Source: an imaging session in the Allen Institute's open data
# A "mismatch" response that depends on where the stripes stop

A mouse runs on a wheel, and vertical stripes slide past in step with its running. Now and then the stripes freeze for a third of a second. Some neurons in the upper layers of visual cortex fire at that moment, and their firing is often read as a prediction error: the animal is moving, so the world should be moving too.

The neuron described here looks like one of those cells. It was almost silent while the stripes followed a fast run, and it gave some of its largest responses when they froze. But it burst at only five of 21 such halts, and in all five the stripes had stopped in nearly the same place. The cell liked that place even when the stripes merely drifted through it. Many of its synapses, watched at the same time, obeyed the same kind of rule. In this one cell in one mouse, the picture on the screen largely decides whether an apparent error signal appears, although surprise may add to its size.

## The cell and the experiment

A layer 2/3 neuron in primary visual cortex collects thousands of excitatory synapses, mostly from other cortical cells. Each releases glutamate according to what its own parent neuron is doing. The receiving cell combines this input with inhibition and fires when the result crosses a threshold. Seeing input and output together shows which properties the cell inherits and which it adds.

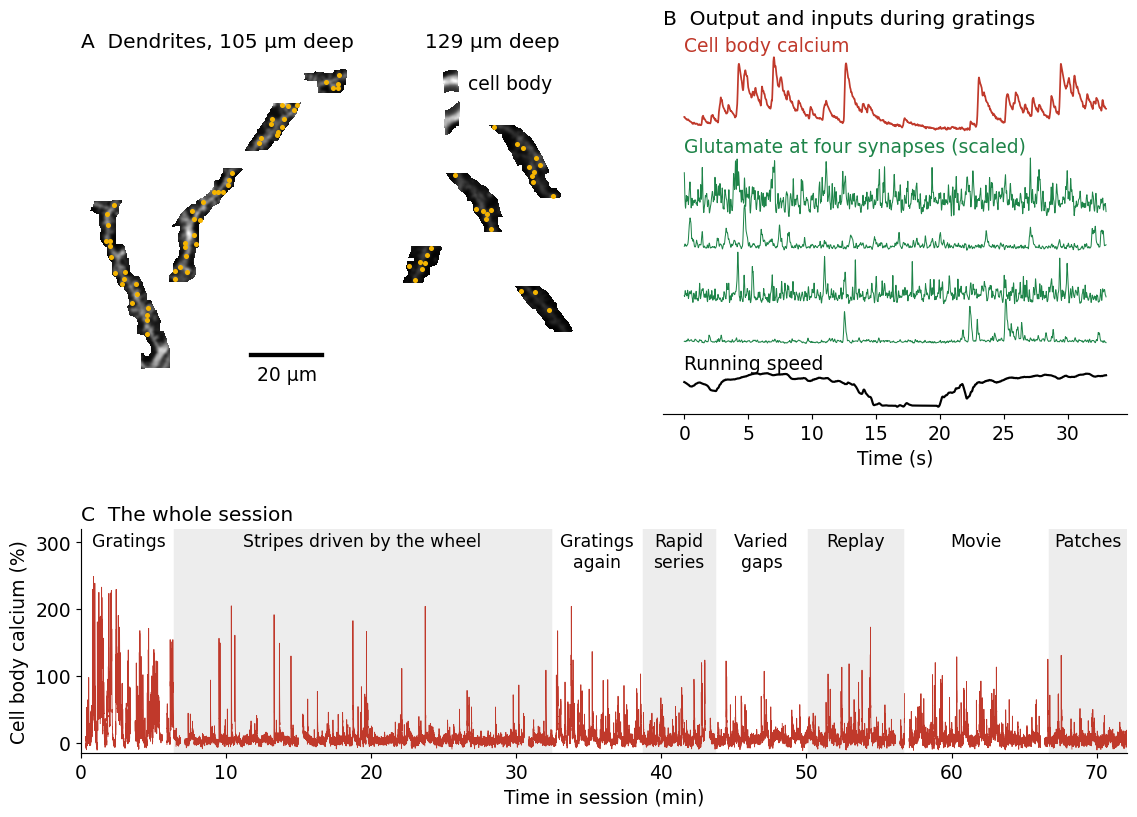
The neuron, presumably a pyramidal cell, lay 130 µm below the surface of the left visual cortex of a 16-week-old male mouse. It carried a green glutamate sensor, iGluSnFR4f, and a red calcium sensor, RCaMP3. A two-photon microscope scanned its cell body and several stretches of dendrite about 115 times a second. Glutamate signals came from 81 distinct spots (yellow in A), called synapses here, although some may contain more than one. Calcium rose in the dendrites together with the cell body, and it stands in for firing.

Responses are given as percentage changes in fluorescence, with cell body responses corrected for the sensor's decay. A "burst" is a response above 50%. "Average glutamate" is the mean over all 81 synapses.

The session lasted 72 minutes (C) and involved no task or reward. It began with brief drifting gratings in 14 directions, separated by grey. For the next 26 minutes the wheel drove vertical stripes. This coupling was broken 35 times each by a halt, a blank screen, a 45° tilt or a flip to horizontal. Tilted and flipped stripes drifted at a fixed two cycles a second. The gratings were then repeated. Later blocks included a replay of prerecorded stripe motion that ignored the wheel, a movie, and small patches for mapping receptive fields. The mouse had already seen the gratings and a few minutes of coupled stripes in an aborted run that day.

The mouse ran for 62% of the session, typically at about 45 cm/s. Screen and microscope timing agreed: the first glutamate responses came at the same delay in both grating blocks, and brain movement tracked the wheel throughout.

## The cell answers a halt at one stripe position

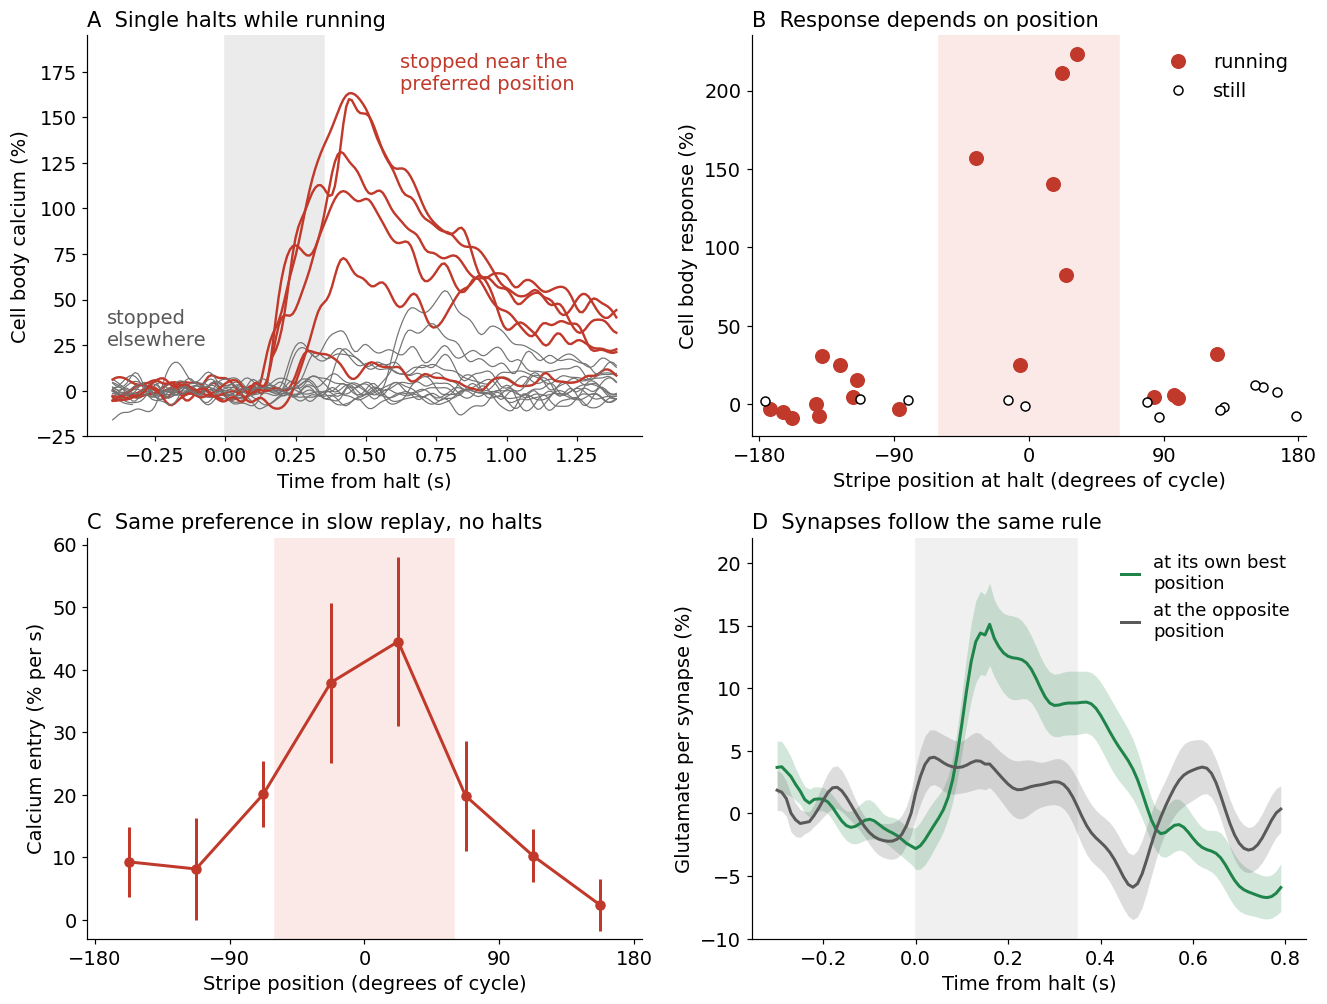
The stripes repeated every 25° of visual angle, and a halt could catch them anywhere in that cycle. Seven halts during running fell within the third of the cycle that the cell preferred, and five of these produced a burst. None of the other 14 did (A, B; p = 0.001). The mean responses were 140% and 7%, leaving out one well-placed halt without a burst that was recorded only in the dendrites. Running speed was about the same in the two groups, 53 and 51 cm/s, so the violated expectation should have been the same too.

The preferred position can be measured without any halts. During replay, when the stripes drifted slowly and independently of the mouse, the cell's activity rose and fell with their position (C; p < 0.001). Allowing 150 ms for the response, the peak lay within about a twentieth of a cycle of the best halt position. A similar trend when the wheel drove the stripes slowly was not reliable.

In the grating blocks, a stationary vertical grating that appeared out of grey near this position caused a burst on 21 of 52 running trials, mostly in the first block. The same grating caused only three bursts in 50 trials when it drifted away immediately. Position was not always enough, however. In a later rapid series, with shorter gratings and no grey between them, the stationary grating gave one burst in 32 running trials.

Speed may explain the silence between halts. During a fast run the wheel pushed about seven stripes a second across each point on the screen. In ten minutes of this the cell produced two calcium events, meaning rapid rises above 30%, or 0.2 per minute. During equally fast running in replay, with about two stripes a second, it produced 6.6 per minute. Cancellation of predicted motion would also give this difference, since replay was both slower and uncoupled. In favour of speed, slow stripes driven by the wheel gave seven events in under two minutes.

The probable mechanism is that of a classical simple cell, which responds when light and dark line up with particular parts of its receptive field. Fast stripes pass through that alignment too briefly. A lucky halt holds it for 350 ms.

This bears on a published dispute. Muzzu and Saleem (2021) argued that a preference for slow motion, amplified by running, can explain mismatch responses. Vasilevskaya and colleagues (2023) replied that such amplification is not enough in layer 2/3. This cell shows that the picture matters, and adds stripe position as a reason why otherwise identical halts give different responses. It does not exclude an extra boost from mismatch. Well-placed halts gave about three times the response to stationary gratings (140% against 48%), and no halt in replay happened to land at the right position during running.

## Synapses report position too

Release at 53 of the 81 synapses followed stripe position during replay. Each had its own best position, and it kept that position when the wheel drove the stripes slowly, with a median difference of only a twentieth of a cycle.

These preferences predicted what happened at halts. A synapse's glutamate rose by 11.4% when the stripes stopped near its best position and by 2.0% when they stopped at the opposite one (D; p < 0.001). Many of the parent neurons are thus probably simple-like cells themselves. Their best positions lay all around the cycle and largely cancelled, but the remainder leaned the cell's way. Average glutamate rose by about 11% at halts in the cell's preferred range, more than twice as much as at other halts (p = 0.01). It also peaked faintly near that position during replay, even at rest, when the cell was nearly silent. The cell may therefore inherit part of its preference from a small imbalance among its inputs.

Position does not explain everything. During running, average glutamate rose by about 4% at badly placed halts and at 45° tilts, whereas it did not change at randomly chosen moments. Blanks gave an uncertain rise (3 ± 2%). None of these events produced a burst, in 14, 18 and 15 trials respectively. At rest, blanks and tilts did not raise average glutamate.

This small rise need not be an error signal. An ordinary 45° grating appearing out of grey produced as much. Average glutamate also sat about 4% below its resting level during fast coupled running, so an interruption may simply release neurons that fast stripes had been suppressing. The brain did not move appreciably at these moments.

## Diverse inputs make a more selective output

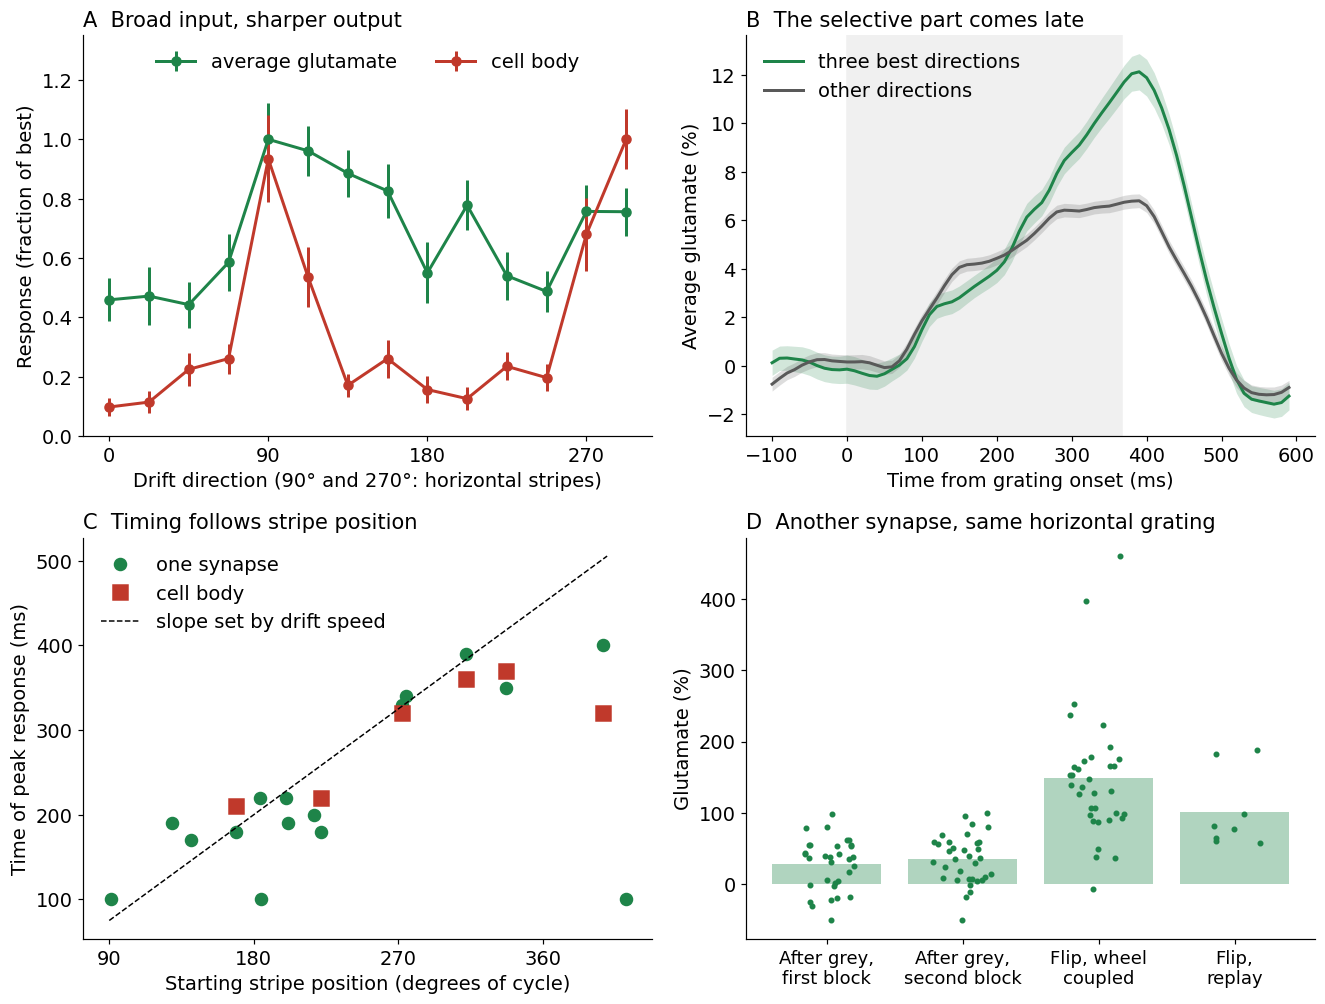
Drifting gratings raised release at 58 synapses and lowered it at three, and 61 distinguished among directions. The cell itself preferred horizontal and nearly horizontal stripes, so its response to halted vertical stripes came from well outside its best orientation. These preferences are approximate: the two directions beyond the cell's best were never shown, and every grating started from the same position and moved less than one cycle.

Its inputs shared that preference only loosely. Of the 61 tuned synapses, 25 preferred an orientation within 30° of the cell's, not reliably more than the 20 expected by chance. During running, the cell's three best directions produced 1.3 times as much average glutamate as the other directions, but 4.1 times as much output (A). On an orientation selectivity scale from zero to one, the typical tuned synapse scored 0.38, average glutamate at most 0.15 and the cell 0.44. Pooling blurs selectivity, yet the cell is selective.

A firing threshold acting on a modest bias could explain part of this, but not all. Several directions that barely drove the cell released as much glutamate as its best one. In the second grating block the input bias all but vanished, while the output stayed selective. Unequal synaptic strengths, inputs on other branches, inhibition or amplification within dendrites could supply the rest.

The inputs were diverse in other ways. Twenty-four had measurable receptive fields, which lay a median of 12° from their common centre. Synapses more than 3 µm apart fluctuated almost independently, with typical correlations below 0.01. Together, the 81 synapses predicted the cell's moment-to-moment activity only weakly (correlation 0.17 on held-out data), as expected of a small, noisy sample of its input.

## A late response can mean waiting for a stripe

Average glutamate began to rise about 80 to 90 ms after a grating appeared. Individual synapses took very different times. Among 33 strongly tuned ones, the time to half of peak ranged from 80 to 340 ms, with a median near 200 ms, and the order was reproducible across separate trials (correlation 0.79).

The early input did not favour the cell's best directions. Between 80 and 220 ms it measured 2.8% for those and 3.6% for the rest. Between 280 and 450 ms the values were 10.6% and 6.6% (B). The cell was correspondingly slow, reaching half of its peak calcium entry after 180 to 340 ms in the first block, depending on direction.

Such delays might suggest feedback from higher areas, but the flips to horizontal point to something simpler. Ordinary gratings always started from the same stripe position, whereas flips started from varying ones. The cell's peak moved with the starting position, from 210 to 370 ms across six bursts, roughly as expected if it was waiting for a stripe to arrive (C; p = 0.001 over all flips). Ten synapses showed the same dependence. Much of the order in which these inputs become active probably reflects the layout of their receptive fields.

Endings were uneventful. Average glutamate fell by half about 90 ms after a drifting grating disappeared, and no synapse gave a reliable separate response to the ending. Leaving a grating out of the regular series left average glutamate unchanged (0.0 ± 0.5%).

## Some synapses answer horizontal more strongly after vertical

The flip to horizontal was by far the most effective interruption for the synapses. It raised release at 25 of them, against at most four for each of the other interruptions. During running, average glutamate rose by 15%, compared with 10% and 4.5% for the same grating after grey in the first and second grating blocks. Only five synapses, however, responded reliably more than in the first block. The cell burst on six of 22 running flips, all at speeds above 50 cm/s. At such speeds its mean response was 112%, against 166% for the same grating in the first block.

The most strongly driven synapse gave 148% at flips but only about 30% after grey (D). It still gave 120% for flips that began near the usual stripe position. Coupling to the wheel was not required: it gave 101% at the eight flips during replay.

At this synapse the enhancement therefore seems to depend mainly on what the mouse has just been seeing. One possible cause is adaptation. Neurons tuned to horizontal would stay rested during minutes of vertical stripes, while the neurons that compete with them tire. Flips were rare in both settings, so a response to visual novelty would look the same.

## Running raises output far more than input

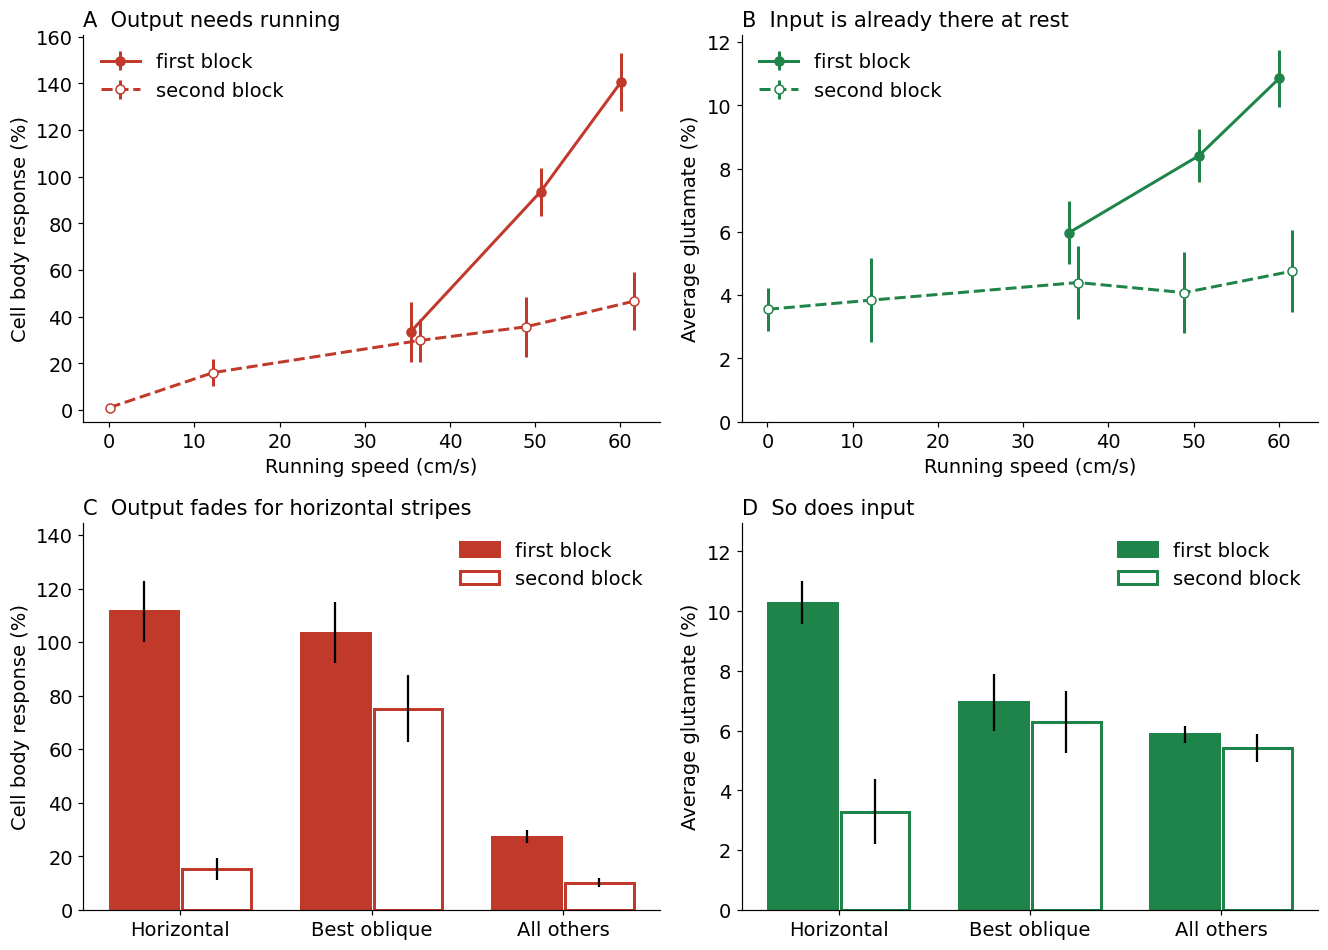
Ninety percent of the cell's 319 calcium events came during running, about ten times the rate at rest. The second grating block offers the cleanest comparison, because the mouse often stopped. The cell's best directions evoked 1% at rest and 40% during fast running (A). Average glutamate for those same trials was 3.6% and 4.5% (B). Visual input was arriving while the mouse stood still, and the cell did almost nothing with it.

Input was not indifferent to running. Across all directions, evoked glutamate rose from 3.1% to 5.2%. For the oblique direction that by then drove the cell best, it doubled, from 3.5% to 7.4%. In the first block, output climbed steeply with speed, but the matching climb in input (B) mostly reflects a lower level of glutamate before each grating.

Sustained effects went both ways and cancelled over the session. Running raised average glutamate by 2.6% in the second grating block and lowered it by 2.3% while the wheel drove the stripes. Five synapses gained more than 10% and four lost more than 10%, and the pattern largely persisted on a grey screen. Brain movement and blood flow could contribute to these slow differences.

Running is known to amplify visual responses in this area (Niell and Stryker, 2010), with neuromodulators and inhibitory neurons both implicated (Pakan and colleagues, 2016). Here it adds some excitation and probably also brings the cell closer to threshold, since trials with similar average glutamate still gave far more output during running. No pupil measurements were available, so running cannot be separated from the arousal that accompanies it.

## Half an hour later, part of the preference had gone

When the gratings returned after the wheel-coupled block, the cell had nearly stopped answering exactly horizontal stripes. At similar fast running speeds its response fell from 112% to 15% (C). Its response to the best oblique direction, only 22.5° away, fell much less, from 104% to 75%. Its weak responses to the remaining directions fell from 27% to 10%.

The selective part of this loss was already present in the input. Average glutamate for horizontal stripes dropped from 10.2% to 3.2% (p < 0.001). It barely changed for the oblique (6.9% to 6.1%) or the other directions (5.9% to 5.4%; D). The red sensor dimmed considerably during the session and may account for some general decline in output. Neither dimming nor a drifting focus readily explains a loss for one orientation in both colours.

Synaptic responses also came later in the second block, by a median of 40 ms, although the first rise and final fall of average glutamate kept their timing. Opposite directions were both delayed, which argues against a simple shift of gaze.

The cause is a guess. Responses to horizontal stripes peaked just as the grating ended, so a slower, less aroused cortex might lose them first, although they were delayed no more than the rest. Alternatively, the 35 horizontal flips may have habituated that pathway. Against this, flips still drove these synapses well later in the session. The cell's output had also already fallen by about a third within the first block, before any flip in this recording. The change should not be taken as evidence of learning.

## What this cell suggests

This neuron tends to burst when a suitable pattern stays in a suitable place for long enough while the mouse runs. A halt during running can meet all of those conditions at once, which makes the cell look like an error detector on average. The evidence is one neuron, 81 synapses and five decisive bursts, and the position rule was noticed in the data before it was checked against replay. It makes a clear prediction for other cells: halting the stripes at chosen positions, with and without coupling to the wheel, should separate the response to the picture from any response to surprise.

